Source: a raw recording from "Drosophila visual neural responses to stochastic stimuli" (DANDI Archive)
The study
The authors alter ion channel expression or block synaptic output in single cell types of the fly's motion-detection circuit and image direction-selective T4 (light edges) and T5 (dark edges) neurons, asking how input timing affects speed tuning.

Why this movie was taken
It is one of many recordings collected to compare manipulated flies with controls. By its label (T4T5_GC6f_Mi1), this female is a genetic control: Mi1 driver, no manipulation. Mi1 is an excitatory input to T4. The optic lobe of a living fly was imaged by two-photon microscopy (930 nm), with GCaMP6f in T4 and T5 (brighter when calcium rises). Left: fluorescence, fixed contrast. Right: change from each pixel's 25th percentile in this clip (dF/F, about -58% black to +648% white). The clip covers 0 to 59.69 s in 195 frames, each averaging 4 raw frames (about 0.31 s, assuming 13 Hz; the series header says 3 Hz, taken to be an error). It is the opening 780 of 12762 raw frames. Visual stimuli were used, but what was shown when is not stored. Frames appear already motion-corrected, so black margins and jumps can occur; horizontal stripes or uniform flicker are probably stray stimulus light. Scale not recorded; orientation may be rotated or mirrored. No structures are labelled.

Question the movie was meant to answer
How does calcium in T4 and T5 neurons change over time during a visual stimulation session in a fly without circuit manipulation, and where in the field?

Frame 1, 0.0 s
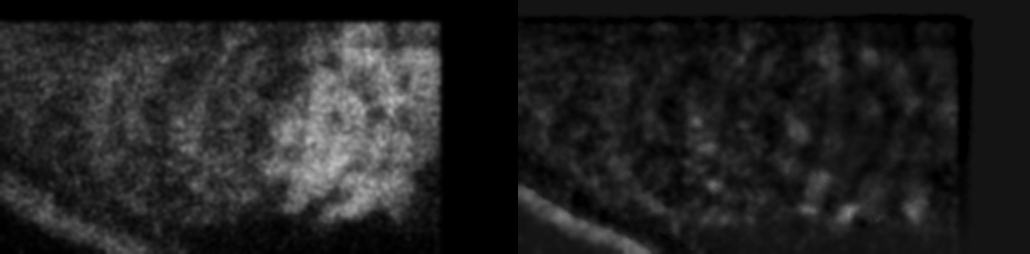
T4 and T5 neurons are the first strongly direction-selective cells in the fly's motion pathway, and their calcium is what GCaMP6f reports here. From other work, T4 dendrites in the medulla compare differently timed inputs, including excitation from Mi1 (PMC5435463), to detect moving light edges, while T5 dendrites in the lobula do the same for dark edges. Both send axons to the lobula plate, where four layers each receive terminals tuned to one cardinal direction. Depolarisation opens voltage-gated calcium channels, so motion in a cell's preferred direction should brighten its processes. This control fly keeps its Mi1 timing intact, giving the baseline for manipulated flies.

At the start, the neurons look mostly quiet. The densest labelled region is probably packed T4/T5 cell bodies, which lie in the cortex behind the lobula plate (PMC6338461); its dark holes would be nuclei, from which GCaMP6f is largely excluded. It is bright in raw fluorescence yet near its own baseline in dF/F. The dimmer, faintly striated tissue beside it is then the likely lobula plate, with curved stripes following its terminal layers. A few small spots there are raised, perhaps single terminals slightly active, or photon noise. The oblique band on the far side from the cell bodies could hold dendrites, but slight displacement could also raise it and the margin under the cell bodies. No stimulus response can be assigned yet.

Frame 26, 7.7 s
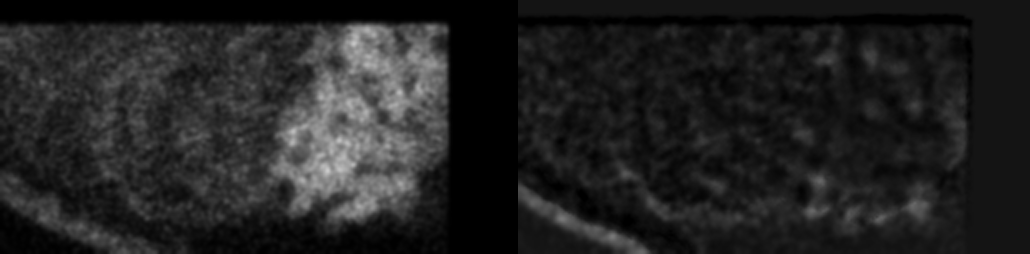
A small group of T4/T5 processes responds at the very start, then the neurons fall silent for about six seconds. A few spots in the striated neuropil, on the side facing the cell bodies, strengthen by 0.3 to 0.6 s, weaken through 0.9 and 1.2 s and are gone by 1.8 s, while fainter spots elsewhere in the neuropil follow the same course. The tissue barely moves until 1.2 s, so this is better read as calcium than displacement: voltage-gated entry stops, pumps clear calcium and GCaMP6f releases it within about a second. What triggered it is unknown; the display or the scanning light switching on is one possibility.

The raised patches along the margin under the cell bodies and the oblique band weaken when the brain shifts, around 1.8 to 3.4 s, and return as it moves back, so here they mostly report tissue displacement. No terminal group rises again through 7.7 s, as expected if the cells lack preferred-direction motion, though the stimulus is unknown. The cell bodies keep their patchy texture near baseline.

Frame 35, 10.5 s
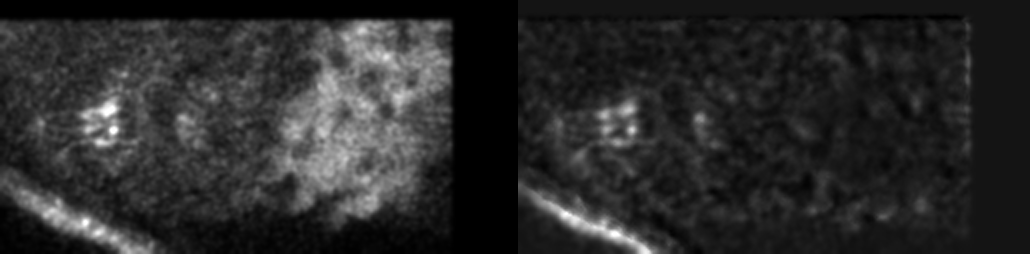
Small groups of T4/T5 processes are now responding, one layer after another. In the striated neuropil, a pair of spots on the side facing the cell bodies emerges faintly at 8.0 s, is strong by 8.6 to 9.2 s and nearly gone by 10.5 s. A second group, roughly opposite it but closer to the oblique band, starts around 9.2 s and becomes a compact cluster with fine processes. The cell bodies look unchanged through 9.8 s, which favours calcium entry over focus drift. From other work, the lobula plate's most frontal layers prefer horizontal motion and the most posterior ones, next to the cell bodies, vertical motion (PMC5582866). A handover across layers could therefore mean that motion changed direction, though an edge reaching other receptive fields remains possible without the stimulus record.

The oblique band responds too. It starts to brighten by 8.6 s, together with a thin process running just inside it, and by 10.5 s it is more than twice its resting brightness. Displacement moves brightness from place to place but should not add this much, so calcium probably rose there, as expected of T4 or T5 dendrites driving the terminals.

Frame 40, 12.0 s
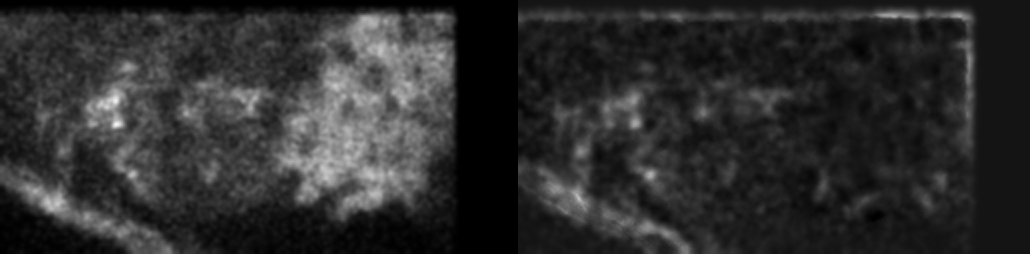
The compact cluster of T4/T5 processes near the oblique band stays active to 11.7 s and weakens by 12.0 s. At about 2.5 s, it outlasts GCaMP6f decay alone, so calcium entry was probably sustained or repeated. A fine, curved neurite beneath it brightens around 11.1 to 11.4 s, perhaps as calcium rises in a connected process.

More processes light up next: an arc along the lower neuropil at 11.4 s, a bead-like row further in at 11.7 s, and spots extending toward the cell bodies by 12.0 s. The cell bodies drift sideways but keep a recognisable texture, so recruitment of further terminals by motion explains this better than a change of plane.

The oblique band peaks near 11.1 to 11.4 s at more than twice its resting brightness and is falling by 12.0 s, nearly in step with the cluster, which fits dendritic calcium. A dark gap, outlined by these active processes, marks unlabelled tissue beside it. The background outside the tissue is also growing lighter, probably stray light from a screen that is brightening. If a light edge is crossing, T4 cells are the likely responders.

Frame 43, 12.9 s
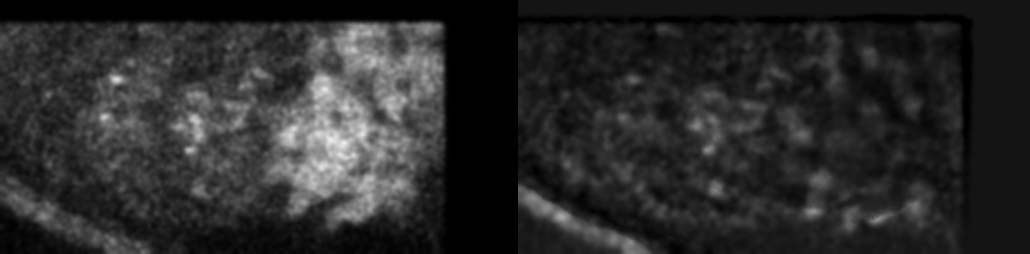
Activity in the T4/T5 processes moves inward, away from the oblique band. The compact cluster there fades between 12.0 and 12.6 s, leaving isolated spots, a pace that fits calcium clearance and GCaMP6f unbinding once input stops. Meanwhile processes beside the cell bodies strengthen to a peak at 12.3 s, stay raised at 12.6 s and are much weaker by 12.9 s. With the cell bodies nearly unchanged from 12.0 to 12.3 s, this opposite behaviour favours local calcium entry, perhaps as motion began to drive a layer closer to the cell bodies, though the stimulus is unknown.

The oblique band falls with the compact cluster and has lost most of its rise by 12.9 s, as calcium in the probable dendrites is cleared. The dark gap beside it fades as the active processes around it dim.

The 12.9 s pattern is less trustworthy because the brain has shifted again. A beaded group midway through the striated neuropil stands out, either newly active or newly in focus. The cell bodies brighten by about a tenth, in patches, which could be a small somatic calcium rise or a slight change of depth.

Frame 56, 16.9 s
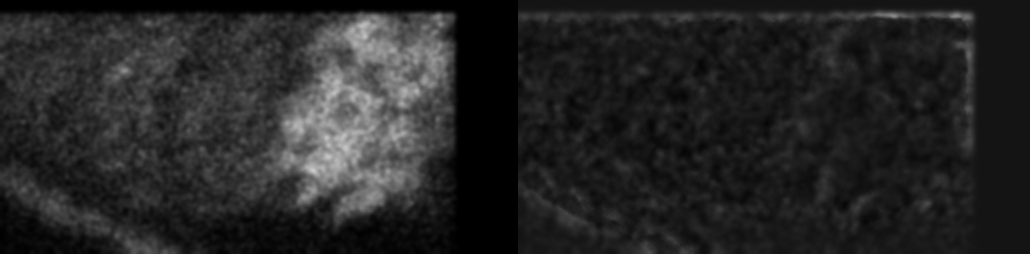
The T4/T5 processes fall back to rest, and the speed suggests that calcium entry simply stopped. The beaded group midway through the striated neuropil, and the spots around it, are largely gone by 13.5 s. The lower-margin signal persists, so the tissue had barely moved. This supports real activity at 12.9 s over a focus change, with pumps and GCaMP6f unbinding clearing the signal in about 0.6 s.

One short, curved segment then brightens weakly at 14.2 s and is faint by 14.8 s. It follows the neuropil's curved striations, so it may be a few neighbouring terminals in one layer answering brief local motion. No strong response follows through 16.3 s.

The oblique band is back near its resting brightness. What remains of its dF/F collapses together with the margin signal when the brain shifts at 16.9 s, so this remainder reports displacement. The background outside the tissue has settled at nearly twice its level before the responses began and stays there. That is expected if a light edge has now filled the screen, and it supports T4 cells as the source of the preceding responses. The cell bodies return toward their earlier brightness.

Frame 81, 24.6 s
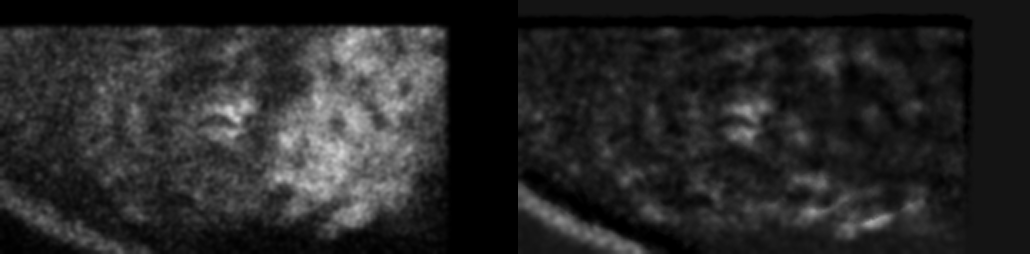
The T4/T5 processes stay quiet for about six seconds, then small groups respond at separate places. No local response stands out from 16.9 to 22.8 s. At 23.4 s a short, intense segment lights up along the lower edge of the striated neuropil, with a weaker group nearer the cell bodies. By 24.6 s both have faded and a forked cluster higher up, beside the cell bodies, is bright.

Local calcium entry explains this better than displacement. The tissue lay in nearly the same place at 19.4 and 20.9 s without the first segment, and the shift at 18.2 s raised the margin and band dF/F much as at 24.6 s without producing the cluster, though a small depth change remains possible. Motion probably drove terminals at different places, and perhaps in different layers, in turn, but the stimulus is unknown.

Unlike in the response from 8 to 13 s, the oblique band stays at its resting brightness here. Whatever drives these terminals is therefore not exciting the probable dendrites in the band, which suggests a different input pathway. The cell bodies show no matching rise.

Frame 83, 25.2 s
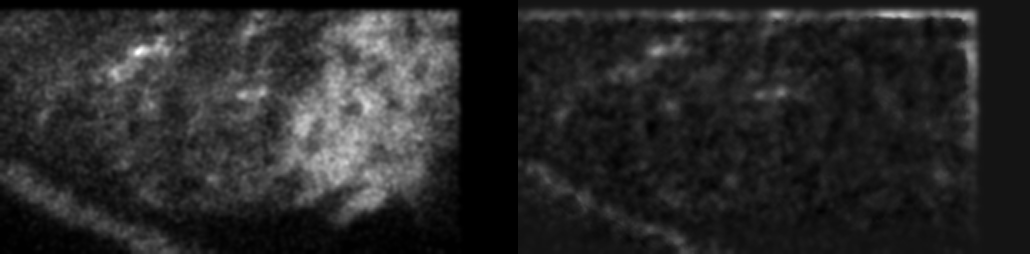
Activity in the T4/T5 processes shifts from one group to another, with some overlap. Beside the dense region, the forked cluster narrows by 24.9 s to two intense spots, probably presynaptic swellings still taking in calcium while the lower prong fades. By 25.2 s these spots are weaker too, a decline fast enough for calcium clearance and GCaMP6f unbinding.

Meanwhile, processes deeper in the striated neuropil, away from the dense region, switch on at 24.9 s as two patches and form a brighter oblique row by 25.2 s. The band and lower margin barely move between 24.6 and 24.9 s, so the row's onset favours real calcium entry. Motion may have reached other receptive fields, or changed direction and recruited another layer; without the stimulus record these cannot be separated.

The brain then shifts by 25.2 s and the margin and band signals collapse, so the fading spots could partly reflect a depth change. The row stays bright through that shift, and the dense region shows no matching response.

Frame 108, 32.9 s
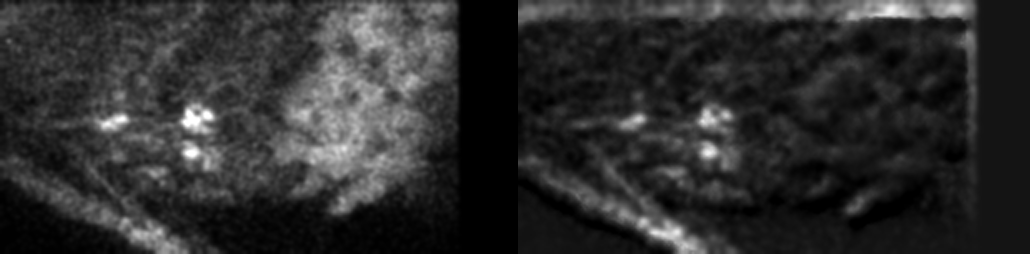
The T4/T5 processes complete one local response, rest, then fire a stronger one elsewhere. The oblique row, in layers far from the cell bodies, is strongest near 25.8 s, and a compact patch beneath it joins in by 26.5 s. The row shrinks to two spots at 27.7 s and is gone by 28.9 s, while the patch lasts until about 29.5 s. Calcium entry was probably sustained or repeated. The oblique band stays at rest throughout, and the background outside the tissue falls to less than half its level at 18 s, probably as a dark edge crosses the screen. T5 terminals are then the likely responders, and a band silent to dark edges fits T4 dendrites in the medulla better than T5 dendrites.

After near silence from 30.5 to 31.7 s, activity returns at 32.0 s. Two intense clusters and a fine neurite are clear by 32.3 s, and a segment nearer the band joins by 32.9 s. The clusters match the pair that opened the response at 8 s, about 24 s earlier, as a repeated stimulus would produce. The thin process beside the band also lights up with them again, so it is probably an active T4 fibre, although the brain shifts at 32.9 s.

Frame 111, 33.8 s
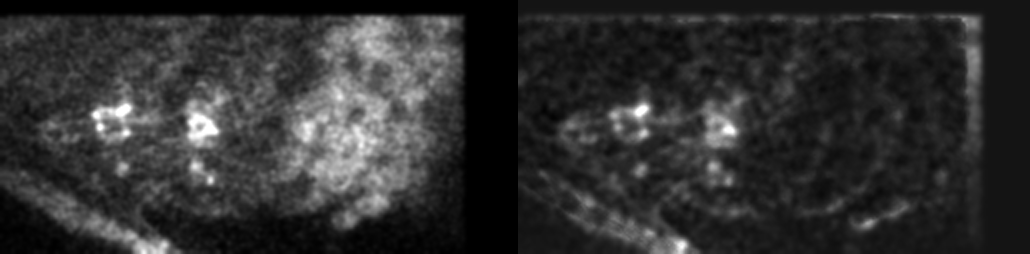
The T4/T5 processes keep responding at the same sites, so calcium entry probably continues there rather than ending as one brief pulse. The upper of the two clusters stays bright throughout, while the lower one weakens and breaks into smaller spots. The segment nearer the oblique band grows upward at 33.2 s and by 33.8 s is a ring of separate beads, with a fainter ring beyond it from 33.5 s. The beads are probably presynaptic swellings of one or a few axon arbors, perhaps wrapped around an unlabelled profile such as a tangential-cell branch. As at 8 to 10 s, activity spreads from the layers facing the cell bodies to those nearer the band.

The brain moves at 33.5 s, and dimming there is probably motion blur, but the texture of the cell bodies is preserved, so the ring is better explained by newly recruited terminals than by a new plane. The oblique band is brightening steadily, now to about one and a half times its resting level, which makes the thin process just inside it harder to separate. This again fits dendrites that are active with the terminals. The cell bodies brighten slightly, by at most a tenth.

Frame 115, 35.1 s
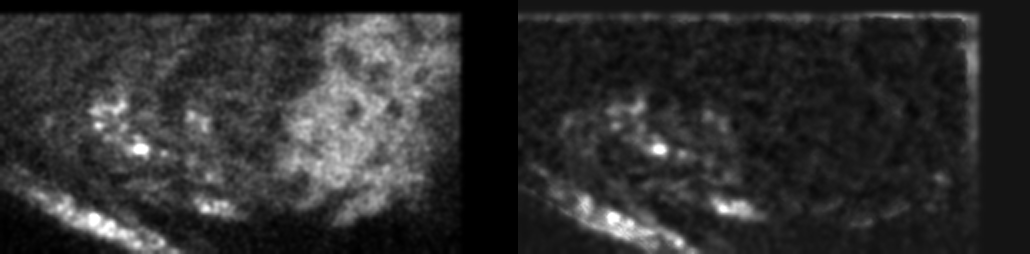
The T4/T5 processes hand activity over to new sites. The ring of beads and the cluster nearer the cell bodies fade from 34.2 to 35.1 s, more slowly than an abrupt stop in calcium entry would predict, so input probably tapered. Around 34.2 to 34.5 s a faint row also extends toward the cell bodies. Meanwhile a compact spot beneath the ring, only faint at 34.2 s, is intense by 34.5 s and stays so, probably a presynaptic swelling with continued calcium entry. By 35.1 s a short segment at the neuropil's lower edge joins in, perhaps as motion reached other receptive fields.

The oblique band gains bright beads at 34.5 s and keeps rising, to more than twice its resting brightness by 35.1 s. Lying opposite the probable cell bodies, and rising whenever the paired clusters respond but not during the row's response at 25 to 29 s, it probably holds T4 dendrites in the medulla, excited by Mi1 and other inputs as a light edge passes. The cell bodies peak about a tenth above their level at 32 s near 34.2 to 34.5 s, then settle, either a small somatic calcium rise or a slight depth change.

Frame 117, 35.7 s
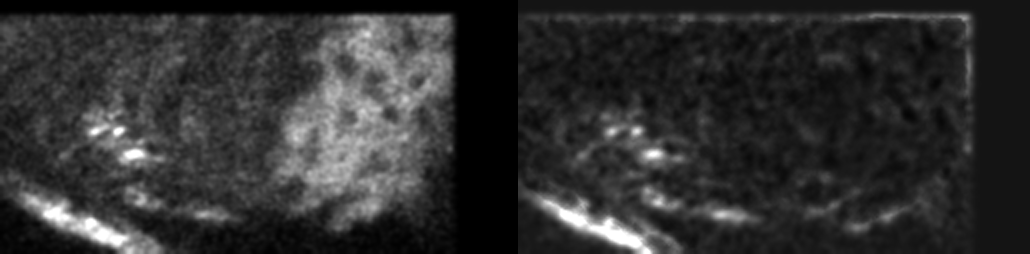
The T4/T5 processes keep one site active while activity around it rearranges. The compact spot stays intense through 35.4 s and only begins to weaken and stretch by 35.7 s. Having lasted over a second since 34.5 s, it probably reflects sustained or repeated calcium entry into a presynaptic swelling. In the ring above it, the outer beads dim while two inner ones strengthen in step, and a fine process curving from them toward the oblique band becomes visible by 35.7 s. They may be swellings on one branch, or neighbouring terminals driven together. A patch beneath the spot also builds up from 35.4 s, as the group nearer the cell bodies fades.

The oblique band is still gaining brightness and reaches more than two and a half times its resting level by 35.7 s. It is now smooth rather than beaded, as if neighbouring dendrites were all active. Slight sideways drift lights up the margin under the cell bodies but cannot add this much light to the band. The background outside the tissue has more than doubled since 31 s, as it rose during the first large response, so a light edge is again probably crossing the screen and driving T4.

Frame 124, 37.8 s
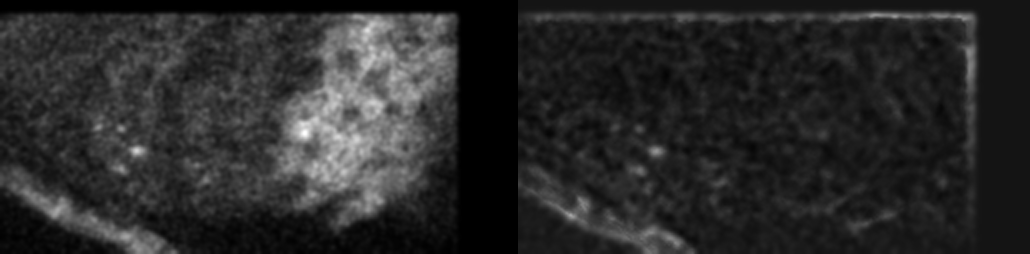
The T4/T5 processes are returning to rest, at different speeds from site to site. The lower-edge segment goes first, mostly by 36.0 s, near the limit of GCaMP6f decay. The two inner ring beads fade in step from 36.3 s and are barely visible by 37.8 s, which fits swellings on one branch or terminals sharing an input. The compact spot dims but remains at 37.8 s, over 3 s after its onset, so its calcium entry probably tapered rather than stopped abruptly. A small spot just beneath it emerges by 36.9 s and persists, perhaps a neighbouring terminal recruited late.

The oblique band is brightest near 36.0 s, then loses about two thirds of its rise by 37.8 s. It declines smoothly alongside the terminals while the texture of the cell bodies stays well matched, so dendritic calcium clearing explains it better than refocusing. Its later and slower fall than that of most terminals suggests that dendrites across the band shut off one after another. A bright spot at the edge of the cell bodies is clearer in raw fluorescence from 37.2 s but barely registers in dF/F. The probable cell bodies show no general response.

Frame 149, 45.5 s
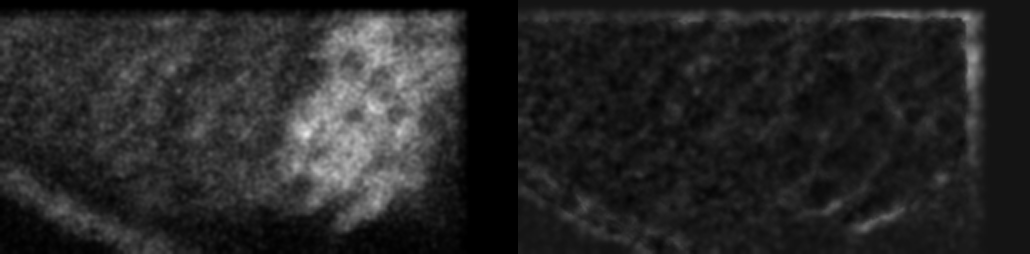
The T4/T5 processes finish the previous response, rest, then produce one brief response at a new site. The compact spot and its neighbours are gone by 39.1 s, apart from a faint patch beneath, so their tapering calcium entry has ended. A small spot in the upper striated neuropil, in the layers far from the cell bodies, appears by 40.6 s and extends into an oblique row of small beads by 41.5 to 41.8 s. A second group, nearer the cell bodies, joins by 41.2 s and is strongest at 42.2 to 42.5 s. Both weaken by 43.1 s and are largely gone by 44.3 s. The order across layers is thus the reverse of the large responses at 8 and 32 s.

The nucleus-like holes of the cell bodies stay almost in place from 40.3 to 44.3 s, making calcium entry more likely than refocusing. The beads are probably presynaptic swellings. The background outside the tissue stays light and steady, so no edge seems to be filling or clearing the screen; a small moving feature or spontaneous activity could drive so few terminals. The oblique band, still slightly raised at first, settles to rest without tracking these beads, and the cell bodies show no matching rise.

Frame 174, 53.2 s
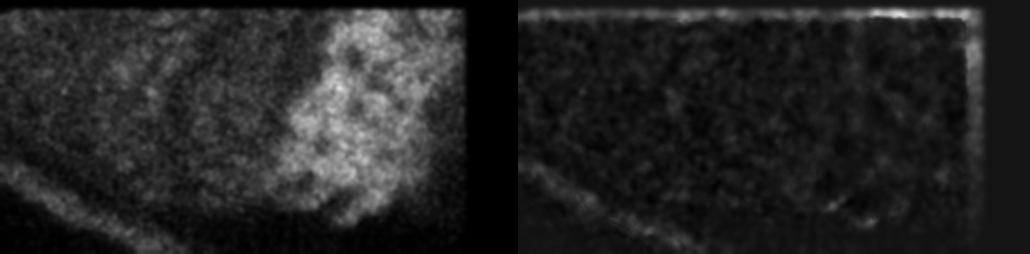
The T4/T5 processes produce one of their most widespread responses so far, then return to rest. After the quiet at 45.5 s, the layer facing the cell bodies starts at 45.8 s, is bright by 46.2 s and by 46.8 s forms one curved row of clusters parallel to the cell bodies' edge. From 47.1 s a compact cluster and lower-edge spots brighten farther from the cell bodies, overlapping the row, which is fading by 48.0 s. The compact cluster outlasts it: it dips near 49.2 s, brightens again by 49.8 s, gives way to an adjacent pair of spots at 50.8 s and is almost gone by 53.2 s. About four seconds of activity needs sustained or repeated calcium entry.

Separated sites along one curve, followed by sites in other layers, could mean that motion changed direction. The later sites match the row and patch at 25 to 28 s, about 24 s earlier. As then, the oblique band stays at rest, and the background outside the tissue falls to about half between 45.5 and 50.5 s, probably a dark edge crossing the screen, so T5 terminals are the likely responders. The brain shifts at 50.2 s, so depth change may alter some spots. The cell bodies show no matching rise.

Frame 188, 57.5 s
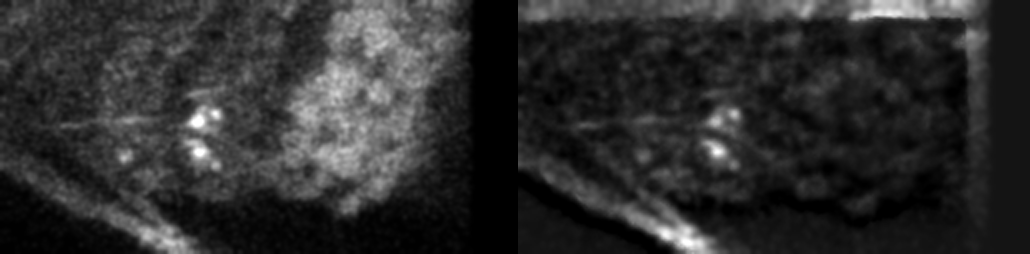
The T4/T5 processes stay at rest for about three seconds, then respond strongly at one place. No sustained local rise stands out from 53.2 to 56.3 s. A faint spot appears at 56.6 s, two beaded groups are visible midway through the striated neuropil at 56.9 s, and by 57.5 s they are intense clusters of separate beads. These are probably presynaptic swellings loading with calcium on one or a few axon arbors. A fine, straight neurite runs from the upper cluster away from the cell bodies, perhaps its supplying axon.

Paired clusters, fine neurite and a thin process beside the oblique band also appeared together at 32 s, and the clusters and thin process near 8.3 s. Three returns about 24 s apart point to a repeated stimulus driving the same cells, and the thin process probably takes part as an active T4 fibre rather than merely coming into focus. The brain shifts by 57.5 s, as it also did at 32.9 s, so movement linked to the stimulus may alter what is seen, but the first appearance at 8.3 s came without a comparable shift. The oblique band is only starting to rise, and the cell bodies show no matching rise.

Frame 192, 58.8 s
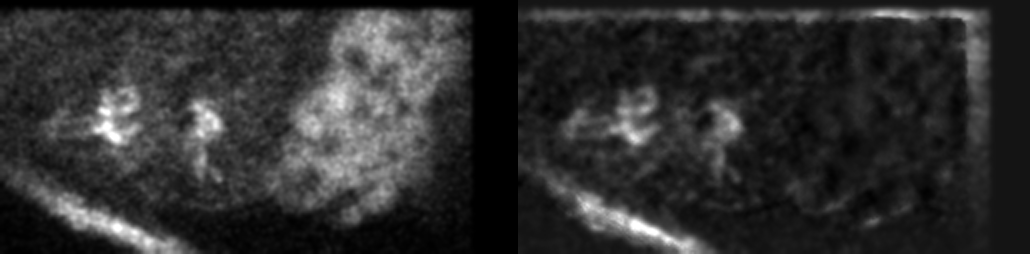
The T4/T5 processes hand activity over from the paired clusters to a second group nearer the oblique band. That group is barely present at 57.8 s, brightens at 58.2 s and forms beads around a dark centre by 58.8 s, probably presynaptic swellings filling with calcium. Fine parallel neurites reach it from the band side and may be supplying axons. Meanwhile the older clusters soften into a partial ring with a tail, so their calcium entry is probably tapering.

The cell bodies barely change from 57.8 to 58.5 s, favouring real recruitment, although the brain shifts by 58.8 s. The same handover, from the layers facing the cell bodies toward the band, followed the onsets near 8 and 32 s. This spacing of about 24 s suggests a repeated stimulus. The other large responses, from 23 and 46 s, fall between and used partly different sites, so two kinds of stimulus may alternate about every 12 s.

The oblique band rises to about twice its resting brightness by 58.8 s, as it did in the two earlier handovers but not in the responses between, and the background outside the tissue starts to lighten again. Both fit T4 cells responding to a light edge. The cell bodies show no matching rise.

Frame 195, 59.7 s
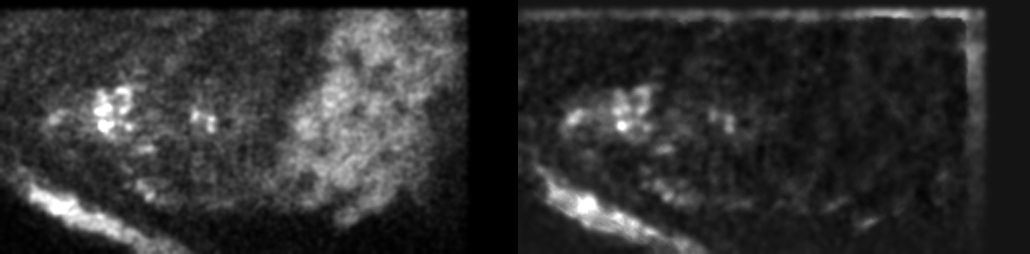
The T4/T5 processes complete the handover toward the oblique band, and recruitment now reaches the lower edge of the neuropil. The group nearer the band stays bright and resolves into separate beads by 59.7 s, probably presynaptic swellings with continuing calcium entry. The older cluster loses its tail and shrinks to two spots, most of its loss coming by 59.1 s, soon after the brain shift at 58.8 s, so clearance and refocusing may both contribute. After that shift the cell bodies stay nearly in place, so the lower-edge spots that appear at 59.4 s and form a beaded row by 59.7 s more likely report new activity. A lower-edge group also joined late in the responses at 11.4 and 35.1 s.

The oblique band gains bright beads from 59.1 s and reaches nearly three times its resting brightness, its highest level so far, while the lower-margin signal does not rise. Similar rises followed the onsets near 8 and 32 s, strengthening the case for a stimulus repeating about every 24 s and for active dendrites in the band, probably T4. The fine neurites I called possible axons fade while their beads persist, so that link is weak.

